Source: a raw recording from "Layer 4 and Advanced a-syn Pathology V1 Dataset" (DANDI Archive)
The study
Alpha-synuclein preformed fibrils, which seed Lewy-like aggregates, were injected into mouse primary visual cortex (V1), and neuronal calcium was imaged there in vivo months later, to follow activity in layer 4 and at an advanced stage of pathology.

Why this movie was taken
It is one of many runs, not chosen for its content and possibly uneventful. It is a spontaneous activity run (session spont02) from live Scnn1a-Cre:GCaMP8s mouse 1303, 3 months after injection; whether this mouse received fibrils or was a control is not stated, nor is whether it was awake. Two-photon imaging shows GCaMP8s, mainly in layer 4 excitatory neurons, which brightens when they fire; aggregates are not labelled. Left: fluorescence, fixed contrast. Right: dF/F of the same field against each pixel's 30th percentile in this clip, black 0% to white +91%; fine speckle is noise and embossed edges are tissue motion. The 59.6 s clip has 150 frames about 0.4 s apart, each averaging 4 raw frames (10 Hz), from raw frames 759-1358 of 3000, so brief events are blurred. Frames were rigidly aligned and smoothed; bleaching was not corrected. The scale is not recorded, and the view may be rotated or mirrored.

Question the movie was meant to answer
What spontaneous calcium activity, if any, occurs in this field, in which places, when, and how coordinated is it?

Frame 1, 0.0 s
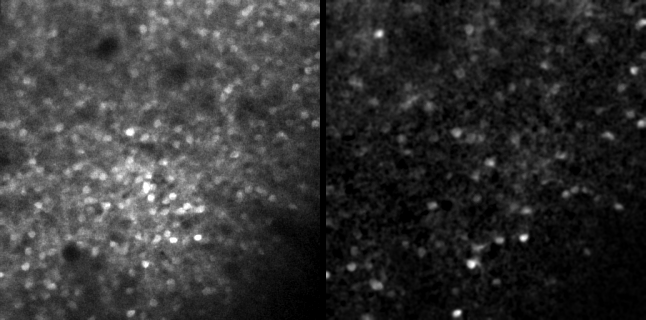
This field is a sheet of mouse V1 neurons, mainly layer 4 excitatory cells, packed closely as small round somata within a haze of GCaMP8s-filled dendrites and axons. Dark round gaps among them are probably blood vessels, which carry no indicator. In V1 generally, layer 4 cells receive thalamic input and excite one another and the upper layers. When a cell fires, calcium enters through voltage-gated channels, and GCaMP8s binds it and brightens. No stimulus is given here, so the run probes the circuit's own activity. Alpha-synuclein aggregates could alter it by impairing synapses, but they are unlabelled and this mouse's treatment is unknown.

At this moment activity is sparse and distributed: about two dozen somata stand clearly above their own baselines, scattered among many quiet neighbours, while the neuropil between them is raised only modestly, by about 7%. That argues against a population-wide burst now. One of the strongest cells lies in the lower part of the field, where a short tapering signal beside it may be a dendrite sharing its calcium rise. Resting brightness is a poor guide, since many bright somata show little dF/F; they probably just hold more indicator or resting calcium. One frame cannot show whether these transients are starting or decaying, or whether the cells fired together.

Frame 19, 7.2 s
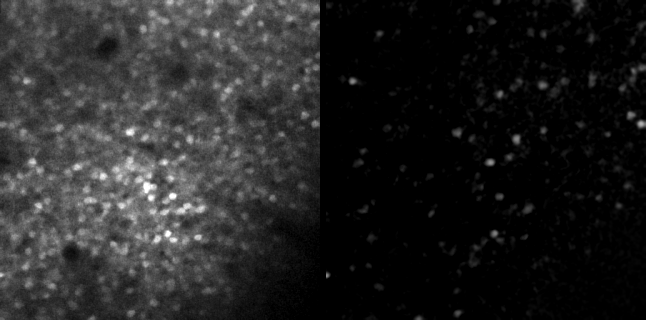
Individual layer 4 neurons take turns being active over these seven seconds rather than firing as one group, with roughly 30-45 somata clearly above baseline at any moment. The strong cell low in the field fades by half within about 3 s, and one near the upper left declines more slowly. Meanwhile a central cell climbs to its peak around 3.6-4.8 s and then weakens, and another cell at the upper left becomes active only by 4.8 s. GCaMP8s normally decays within a fraction of a second to about a second after a brief burst, so signals lasting several seconds probably reflect repeated firing.

Between 6.8 and 7.2 s the haze of neuropil drops by about 9% in one 0.4 s step, across almost the whole field. The active somata stay as numerous as before, so local firing does not stop with it. A shared withdrawal of synaptic and axonal activity, as in a brain-state change, could do this. However, vessel lumens dim by nearly the same fraction, so slight axial movement or reduced excitation light fits equally well unless out-of-focus light fills the vessels.

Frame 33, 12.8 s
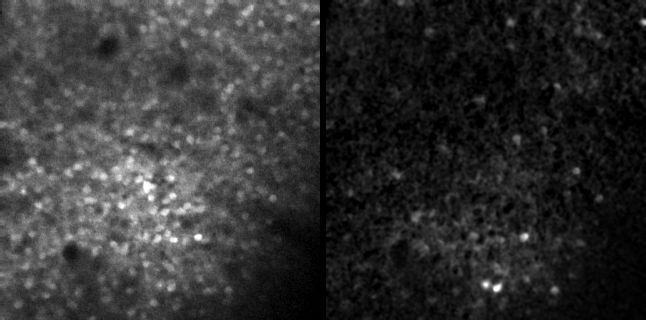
Most active layer 4 somata now fall quiet together. About 25 are clearly active to 8.8 s, 12 at 9.2 s and only 6-12 from then to 12.8 s. A fall across so many cells within a second suggests loss of a shared drive, perhaps with a change of brain state, although nothing here records the animal's state.

The haze swings as well: it plunges by about 10% at 8.8 s, recovers by 10.0 s, sinks again from 10.4 to 11.6 s and then climbs 17% by 12.8 s, when it is strongest in the lower field. Vessel lumens brighten as much as the tissue in that last climb, so scattered light, a focus shift or a change in excitation must contribute, and the haze alone cannot be read as synaptic calcium.

A few cells are active against this lull. A lower-left cell lit at 8.0 s fades over about 2-3 s. In the lower cluster one cell is active from 10.8 to 11.6 s and its immediate left neighbour takes over by 12.0 s. Below them, two adjacent cells switch on together between 12.0 and 12.4 s. That pair may share input, but one coincidence cannot establish it.

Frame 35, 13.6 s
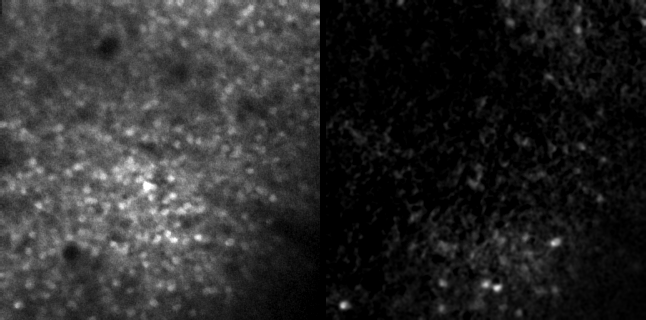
Firing passes to different layer 4 cells, all in the lower part of the field, while the tissue itself shifts. The adjacent pair stays active through 13.6 s, slightly dimmer, so its calcium rise outlasts a single brief GCaMP8s transient and probably reflects repeated spikes. A cell at the lower-left corner switches on by 13.2 s, one left of the pair strengthens to 13.6 s, and another at the right of the lower cluster brightens as its neighbour there, active since about 11.6 s, fades. These compact, soma-sized changes in opposite directions are hard to explain by movement alone.

The neuropil is less trustworthy here. At 13.2 s the tissue shows streaked, embossed edges, and by 13.6 s signal falls across the left and centre but remains in the lower middle and rises at the upper right. Such an uneven pattern fits a tilt or axial shift of the brain, perhaps from a body movement, at least as well as lost synaptic activity. Even so, both the firing somata and the raised neuropil lie mainly in the lower field, which would also fit activity confined to that patch of cortex.

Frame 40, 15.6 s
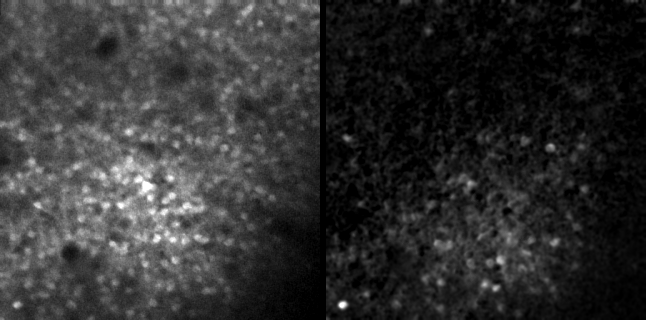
Layer 4 cells here fire on different timescales. A cell near the left edge, quiet at 14.0 s, jumps to a strong signal by 14.4 s, holds to 14.8 s and falls to about half by 15.6 s. That fast rise and roughly one-second decay fit a single brief burst followed by calcium clearance and GCaMP8s unbinding. The lower-left corner cell instead stays bright throughout, so it is probably still spiking repeatedly. The adjacent pair holds until about 15.2 s, then weakens in both cells together, which modestly strengthens the case for shared drive. In the lower-right cluster, the cell bright at 13.6 s declines while its left neighbour peaks at 14.8-15.2 s, and another cell farther up on the right emerges by 15.2 s.

Neuropil signal returns from 14.8 s and by 15.6 s is about 15% above its usual level in the lower field but only about 2% above it elsewhere. Renewed local synaptic activity would do this, especially as most active somata lie there too, but streaked edges at 14.8-15.2 s mean the tissue is still moving, so realignment remains possible.

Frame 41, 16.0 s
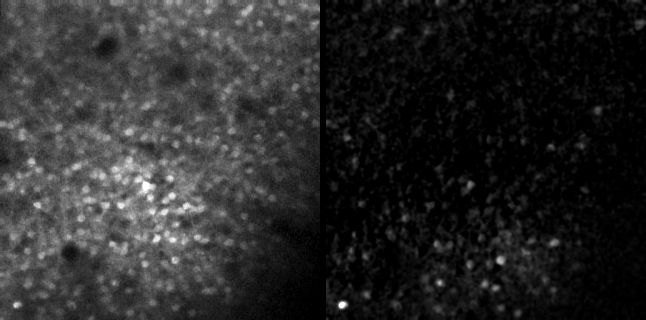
Local firing outlasts another abrupt loss of the surrounding haze. Between 15.6 and 16.0 s neuropil signal falls to near baseline through the centre and left and thins in the lower middle, yet several somata hold. The lower-left corner cell is undimmed, a cell below the lower-right cluster that switched on at 15.6 s stays strong, and a small cell near the bottom, left of the adjacent pair, nearly doubles its signal. These cells are probably still spiking, or their calcium has yet to clear.

Others dim. The adjacent pair loses about as much as the haze around it, so this frame alone does not show its firing ending, and a cell well above the cluster on the right drops from bright to faint. That last drop could end a brief burst, but 0.4 s is also short enough for a shift out of focus.

A network-wide pause in synaptic input could empty the neuropil this fast. However, vertical streaking at the lower left shows that the tissue is still moving, so movement probably contributes.

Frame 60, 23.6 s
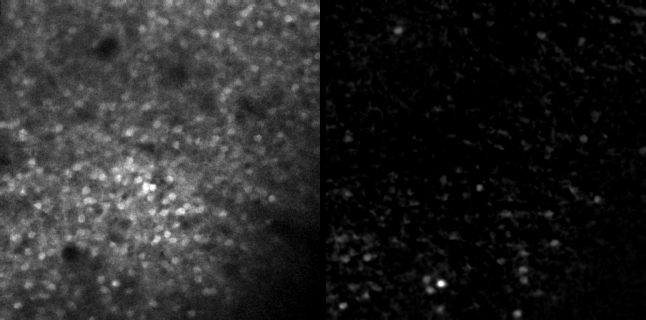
Layer 4 activity is now concentrated in the lower field, where one neuron fires for far longer than its neighbours. Through this stretch roughly one in seven lower-field somata is clearly active, against about one in thirty elsewhere. The small cell near the bottom, left of the former pair, rises from 16.0 s, dips at 17.6-18.0 s, peaks near 21.2 s and is still the strongest or nearly so at 23.6 s. It holds through both quiet and streaked frames, so movement is an unlikely cause; repeated spiking or slow calcium clearance is likelier. Pathological hyperactivity cannot be inferred from one cell.

Other activity is briefer. The adjacent pair is silent by 17.2 s, and the lower-left corner cell, sustained until 19.2 s, then weakens unevenly. At 20.0 s a cell near the left edge and one in the lower cluster are strong; by 21.2 s the first has fallen by about half and the second is gone, consistent with short bursts.

Neuropil signal surges at 18.0-19.6 s, mainly in the lower field, then falls field-wide to a minimum at 21.6-22.0 s. Shared synaptic input could do this, but the tissue shears and its resting structure blurs during the surge, so movement probably contributes. The persistent cell spans this whole rise and fall, so its firing is not simply tied to the haze.

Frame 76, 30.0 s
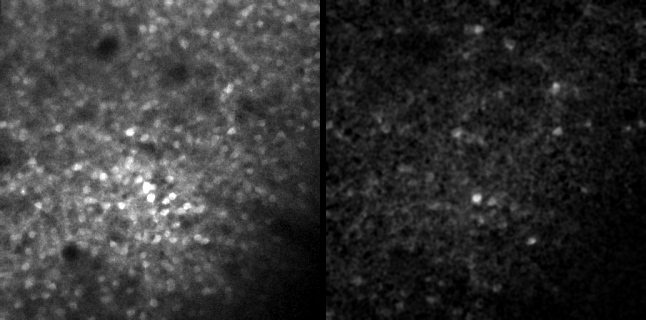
Layer 4 falls to its quietest so far, from about 15 clearly active somata at 24-25 s to about 5 at 28-30 s, as one of its longest firing episodes ends. The persistent cell near the bottom stays strong to 24.8 s, fades clearly between 25.6 and 26.8 s, and is almost gone by 28.8 s. That gradual loss fits slowing or stopped spiking with calcium clearance; its weaker left neighbour fades on a similar course, which hints at a shared loss of drive.

In the centre, a soma strengthens to 26.8 s. By 28.0 s it is dimming while the cell directly below it is brighter and stays so through 30.0 s. Both are visible at once, so this is not one cell displaced; whether one drives the other is unknown. A lower-right cell is active from 26.0 s, peaks near 27.6 s and then weakens.

Neuropil signal drops about 9% across the whole field in one step at 25.6 s, then returns in two jumps: at 28.4 s, mainly in the upper field, and at 30.0 s, mainly across the centre, where several somata rise too. The tissue is steady during these regional rises, so increased local synaptic activity is more plausible here than for the field-wide drop.

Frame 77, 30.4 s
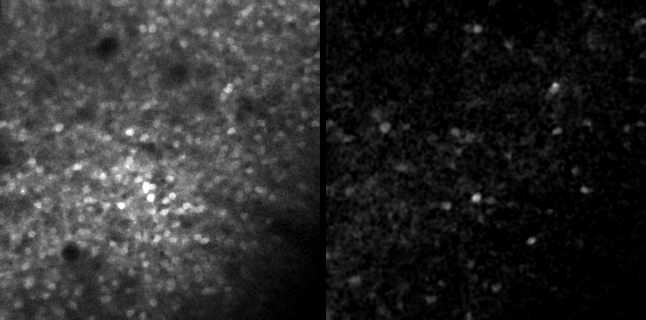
Layer 4 somata keep their calcium signals, and a few others gain them, as the surrounding neuropil falls back within 0.4 s. The haze that built up by 30.0 s drops most in the centre and right, leaving a faint remnant in the lower left. The bright central cell dims only slightly, and the lower-right cell and one at the upper right persist, so they are probably still spiking or have calcium left to clear. The central cell's right-hand neighbour fades instead.

Meanwhile, a soma just left of the central cell, one farther out toward the left edge and one at the right rise from faint or near-baseline signal. Their opposite direction to the haze fits new local firing, though one frame cannot show whether it lasts.

A sudden fall in synaptic and axonal activity could empty the neuropil this quickly. The tissue does not move sideways, and resting cells keep their shape, so a large shift is unlikely, but a slight axial shift or a dip in excitation light cannot be ruled out.

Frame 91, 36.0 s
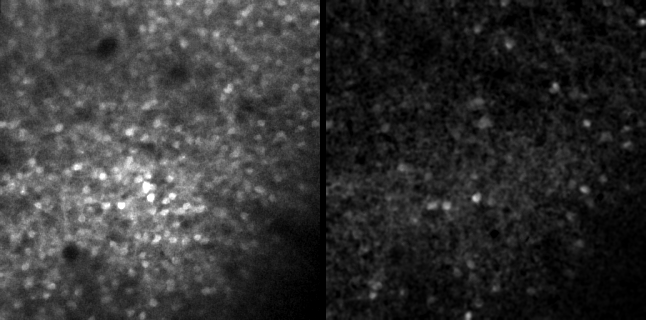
Sustained firing by a few layer 4 neurons continues across another neuropil low. The central cell, active since about 28 s, remains bright to 33.2 s, weakens by 35.2 s and partly recovers at 36.0 s. Two widely separated cells, at the bottom edge and upper-right corner, both jump at 31.2 s, peak by 32.4 s and decline to about half by 36.0 s. Their similar timing hints at a shared drive, but one episode cannot establish it. A right-hand cell instead appears at 34.0 s, peaks near 35.2 s and weakens, while the lower-right cell is weak by 35.2 s and nearly gone by 36.0 s.

The left-edge cell that rose at 30.4 s was brief, but the soma just left of the central cell flares repeatedly. It and its own left neighbour brighten together at 36.0 s, as haze returns broadly. With the tissue steady, renewed synaptic input is plausible and could recruit these cells, though a slight focus shift could also raise the haze.

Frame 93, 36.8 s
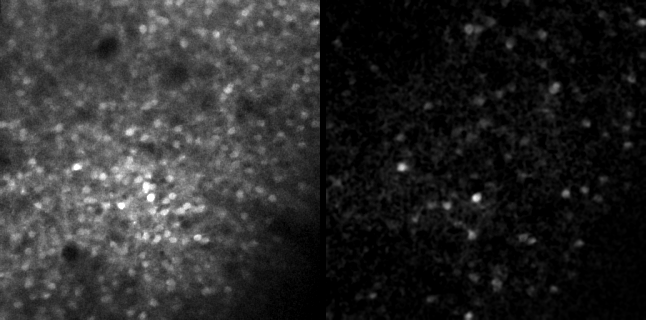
A layer 4 neuron to the left of centre starts firing just as the surrounding haze drains away. Its soma is faint at 36.0 s, strong by 36.4 s and still bright at 36.8 s. That fast rise fits a burst of spikes; its hold could be continued spiking or calcium not yet cleared. The central cell stays bright, even slightly brighter, so its long episode continues.

Neuropil signal falls over the same 0.8 s to near baseline. The two cells left of the central one fade with it but not in step: the outer one drops by 36.4 s, the inner mainly afterwards. Their joint rise therefore looks less tightly coupled than it did at 36.0 s.

Below the central cell, another soma emerges faintly by 36.4 s and strengthens by 36.8 s, with a thin line running from it that may be its dendrite. Fading synaptic input could clear the haze and leave scattered somata standing out. The tissue holds still meanwhile, so these starts are hard to attribute to movement.

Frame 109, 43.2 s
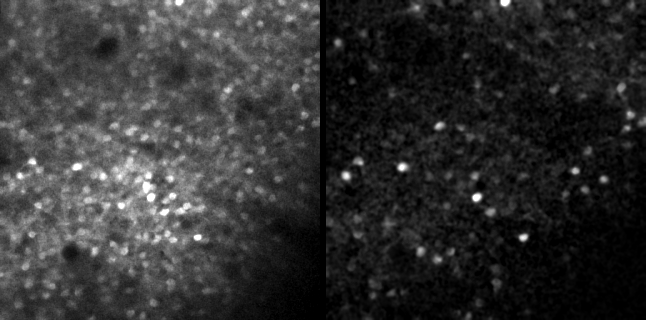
Layer 4 is being recruited: the number of clearly active somata rises from about 12 to about 25 between 36.4 and 38.4 s and stays there, mostly outside the lower field. Long firing episodes overlap across the sheet, each on its own schedule. The neuron left of centre that started at 36.4 s is still active at 43.2 s, so this is repeated spiking rather than one burst followed by slow clearance. The central cell instead weakens by 38.8 s, recovers at 40.0 s, dips again and is at its strongest from 42.4 s, as if firing in separate bouts. A left-edge cell, near baseline at 40.0 s, is strong by 41.2 s and then declines slowly.

Two adjacent cells in the lower-right cluster trade dominance: right at 38.0 s, left at 38.8 s, right at 40.0 s, then left from 41.2 s. The tissue holds still, so this is not displacement; whether they compete or simply fire independently is unknown.

Neuropil signal nearly vanishes at 42.0 s while the strongest cells persist, again separating their firing from the haze. As it returns at 43.2 s, several other somata brighten, including one at the top edge; shared input could recruit them.

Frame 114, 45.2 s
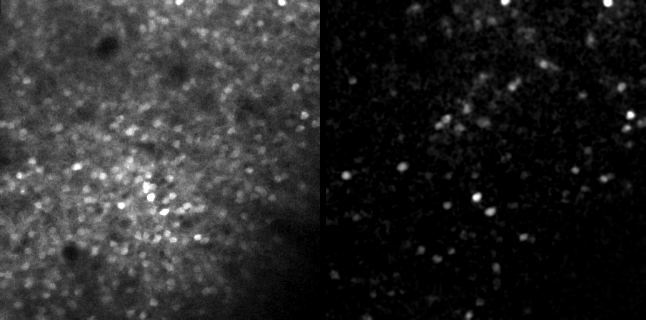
A group of layer 4 neurons above the centre becomes active together, while older firing episodes wane. One soma there strengthens to 44.0 s; by 44.4 s it is joined by an immediate neighbour, with two more cells rising to their right. By 44.8-45.2 s somata farther toward the upper right have also risen, in a region where the neuropil brightened most. The tissue barely moves, so shared input or local excitation is a likelier recruiter than displacement, although several of these signals are blurred or tailed and a slight axial shift cannot be excluded. The first soma dims as its neighbour appears, so even here cells are not in lockstep.

A cell at the top edge switches on strongly at 44.4 s and holds, probably firing repeatedly, though being at the edge it could have been carried partly into view. Just below the central cell, which stays strong throughout, another brightens at 44.4 s. The long-active neuron left of centre instead fades after 43.6 s, and the lower-right cluster's left cell weakens too.

Neuropil signal drops by 45.2 s, most in the upper right, again leaving active somata standing; reduced synaptic activity or a focus shift could explain this.

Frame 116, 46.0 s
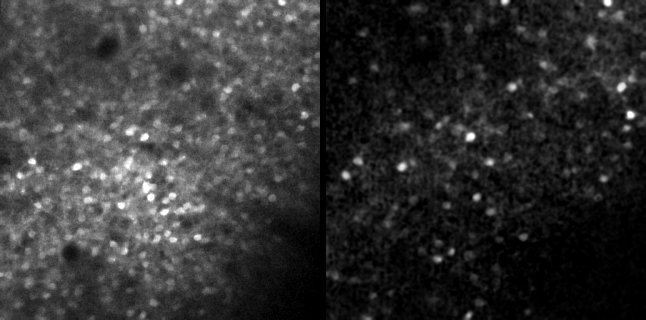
Firing passes from the loose group above the centre to a single layer 4 neuron at its lower edge. That soma is undetectable at 45.2 s, moderate at 45.6 s and among the brightest by 46.0 s, in a compact shape that fits a burst of spikes still building calcium. A second cell below and to its right switches on only by 46.0 s, as does one beside the already active left-edge cell. The long-active neuron left of centre, half-faded at 45.2 s, brightens again, so its episode was dipping rather than ending. The earlier group fades meanwhile; its joint activity lasted only about a second.

The central cell, active in bouts since about 28 s, drops by about a third by 46.0 s, and its lower-right neighbour dims more gradually. Probably both are spiking less, though one low frame may be just another pause.

Neuropil signal returns strongly, by about 9% from 45.2 to 46.0 s, except in the lower field. The tissue is steady and many upper-field somata rise with it, so shared synaptic drive is plausible there, although the cells that fall show that it does not act on all of them.

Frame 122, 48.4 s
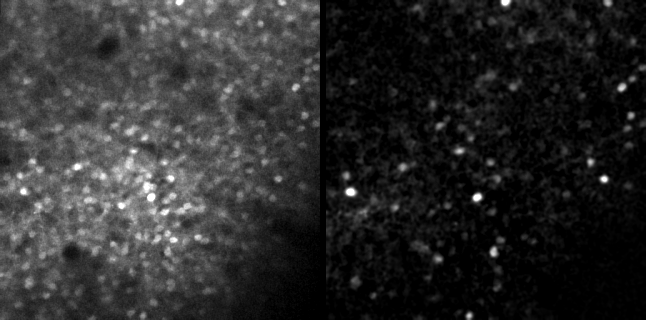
Firing is handed to a new set of layer 4 neurons, each starting at a different time, as the haze drains. A cell just below the active left-edge cell appears at 46.4 s, is strong by 46.8 s and holds, while that older neighbour fades. The soma below the group above the centre stays bright to 46.8 s, then declines over about 1.5 s, consistent with a short bout ending and calcium being cleared.

A soma in the central cluster, dim at 46.0 s, strengthens to 47.6 s and stays strong, so at least one cell there was pausing rather than finished. On the right, two nearby somata rise together at 48.0-48.4 s, as two cells above them weaken; shared input is possible but unproven. A lower-centre cell also switches on at 48.0 s.

Neuropil signal falls gradually after 46.8 s, with little streaking. Reduced synaptic activity is plausible, slow axial drift less likely to explain the opposing somatic changes.

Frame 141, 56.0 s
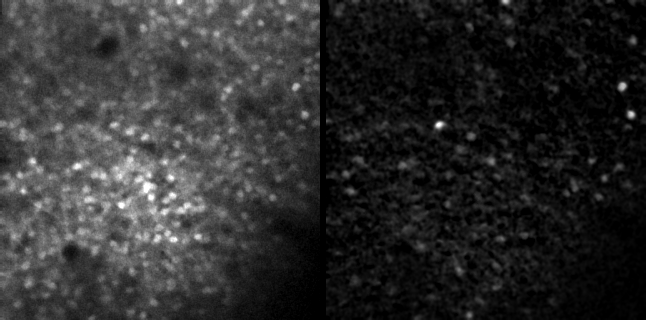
Several long firing bouts wind down, but layer 4 as a whole stays active until the end of this stretch: about 25-35 somata are clearly above baseline to 55.2 s, then only 14 by 56.0 s. So abrupt a fall across cells suggests loss of a shared drive. The cell below the older left-edge neuron stays strong to 52.0 s, then fades, while the central-cluster soma weakens by 49.6 s and falls to less than half by 50.8 s. The two right-hand somata that rose together part ways: the lower remains stronger at 52.0 s, and both are faint by 56.0 s. Their joint start therefore gives little evidence of lasting shared drive.

Other cells fire in repeated bouts. A soma above and left of centre is bright at 49.6-50.8 s, dims at 51.6-53.6 s and is strong again at 54.0 s within a patch of raised neuropil. Near the right edge, one neuron dips at 53.6 s and recovers, while the one below it stays active throughout, so their earlier weakening was only a pause.

At 54.8 s haze and many upper-field somata rise together with the tissue nearly still, so shared synaptic input could recruit them. Streaking at 55.6-56.0 s shows that movement accompanies the decline that follows.

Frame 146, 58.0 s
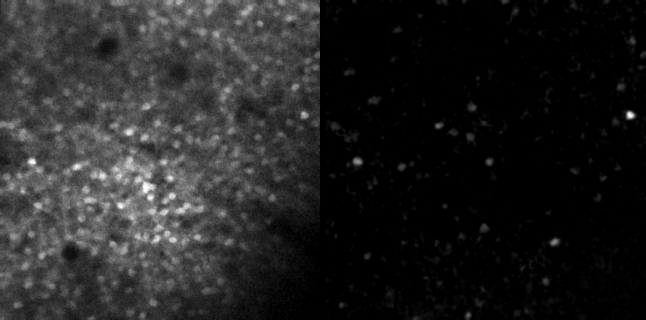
A layer 4 neuron at the lower right fires a fresh burst while most of the sheet stays quiet. Its soma, near baseline at 56.0 s, is strong by 56.4 s, then declines gradually but remains visible at 58.0 s. That tail is long for a single brief GCaMP8s transient, so a few later spikes probably prolong it. A weaker cell just below it appears by 56.8 s and also fades.

Neuropil signal rises around the same time, but only in the lower field, where it peaks at 56.8 s at about 8% above its usual level while the rest lies slightly below it. It is nearly gone by 58.0 s. Local synaptic activity could link haze and cells, and the field's lower part again behaves as a separate patch, although uneven axial movement could also produce a regional rise.

Elsewhere, the soma above and left of centre winds down steadily. Of the two right-edge neurons, the upper fades while the lower stays strong, so they are not firing in lockstep. A left-edge cell strengthens at 57.6 s and persists through the final haze loss, again showing sparse firing on individual schedules.

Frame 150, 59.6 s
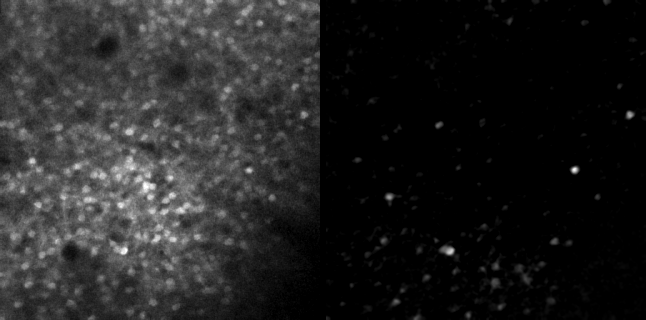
Three more layer 4 sites start firing, each on its own schedule, while the upper field stays almost silent. A right-hand soma appears by 58.4 s, peaks near 58.8-59.2 s and remains strong. A lower-centre signal, faint at 58.4 s, is bright by 58.8 s and still concentrating at its right end at 59.6 s; its elongated shape may be two touching cells. To its upper left, a third soma fires by 59.2 s with thin extensions, probably dendrites sharing its calcium rise. The left-edge cell instead fades by 58.8 s, so its bout was short, while the lower right-edge neuron, active almost without a break since about 43.6 s, weakens only gradually.

Neuropil in the lower field recovers to almost its usual level at 58.8-59.2 s while elsewhere it sinks to about 11% below. That repeats the regional pattern seen at 56.8 s, so local synaptic activity is plausible, though uneven axial movement could recur there too. The clip ends quieter than it began, with about 15 clearly active somata against roughly 25-45 in the first seconds; whether pathology shapes this cannot be judged here.

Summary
Layer 4 excitatory neurons in V1 fire, calcium enters, and GCaMP8s brightens their somata, while the surrounding dendrites and axons report pooled local activity. Without a stimulus, this network stayed sparsely active: a changing minority of scattered cells fired, and no burst recruited all somata.

The level of activity changed in epochs. About 30 of 266 detected somata were clearly active up to 8.8 s, about 8 by 9.2-12.0 s, 15 from 12 to 26 s, 9 from 26 to 36 s, 28 from 36.4 to 55.6 s and 16 after that. The second-longest epoch was also local: at 12.4-25.6 s about 14% of lower-field somata were active against 3% elsewhere, whereas after 36 s the upper and central field led.

Some transients were short, such as the left-edge cell at 14.4-15.6 s. Others lasted many seconds: a cell near the bottom from about 16 to 27 s, a central cell in bouts from about 28 s, a neuron left of centre from 36.4 s to beyond 47 s with a dip at 45.2 s, and a right-edge neuron from 43.6 s to the end with one pause. Sustained or repeated spiking probably prolonged these.

Neuropil rose and fell by up to about 10% either way, with field-wide drops at 7.2, 8.8, 10.4 and 25.6 s and more regional rises at 13.2, 30.0, 46.0 and 56.8 s. Movement accompanied those at 13-20 s and 55-58 s.

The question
The movie answers this well for place and time, partly for coordination. Spontaneous activity occurs across the field, with different cells active at 0.0, 15.6, 36.0, 46.0 and 59.6 s. Second by second, timing is mostly individual, since neighbours often start, fade or alternate separately.

On slower scales the cells are weakly coordinated. Their mean pairwise correlation is about 0.04, small but above the near-zero value of time-shifted traces, and cells within the lower or the remaining territory correlate more than cells across them. The falls near 9 and 56 s and the rise at 36-38 s involve many cells at once. The resting structure of the tissue hardly changes between epochs, so a lasting focus change is an unlikely cause, but brief movement could affect single frames. One minute holds few such epochs, 0.4 s sampling hides fine synchrony, and pathology effects cannot be judged.

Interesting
1. Activity rises and falls in epochs, and a lower territory is active while the rest is quiet. Changing arousal, eye or body movement, or separate thalamic inputs to two patches of cortex could explain this. I am fairly sure of the epochs and territories, unsure of the cause. Pupil and running records with retinotopic mapping would test it. In other work, awake mice nine months after striatal fibril injection showed more spontaneous activity and synchrony in layer 2/3 of somatosensory cortex (PMC8643497), so fibril and control mice should be compared on exactly this measure.

2. Some neurons stay active for many seconds while neighbours fire briefly. Among the brightest cells the longest bout has a median of about 3 s, and about a third last 4 s or more. Persistent drive, high excitability or impaired calcium clearance could explain this. Targeted electrophysiology would separate spiking from slow clearance, and labelled aggregates would show whether such cells carry pathology.

3. Somatic firing outlasts neuropil collapse (7.2, 42.0 s). The steep drops are nearly uniform, and vessel lumens change by about the same fraction as the tissue, so the haze may be out-of-focus light from many axons and dendrites, or an axial or excitation change. I am sure of the separation, unsure that the haze is synaptic. Similar swings occur in this mouse's other run and in other mice. A calcium-independent second fluorophore and axon-restricted GCaMP would decide.

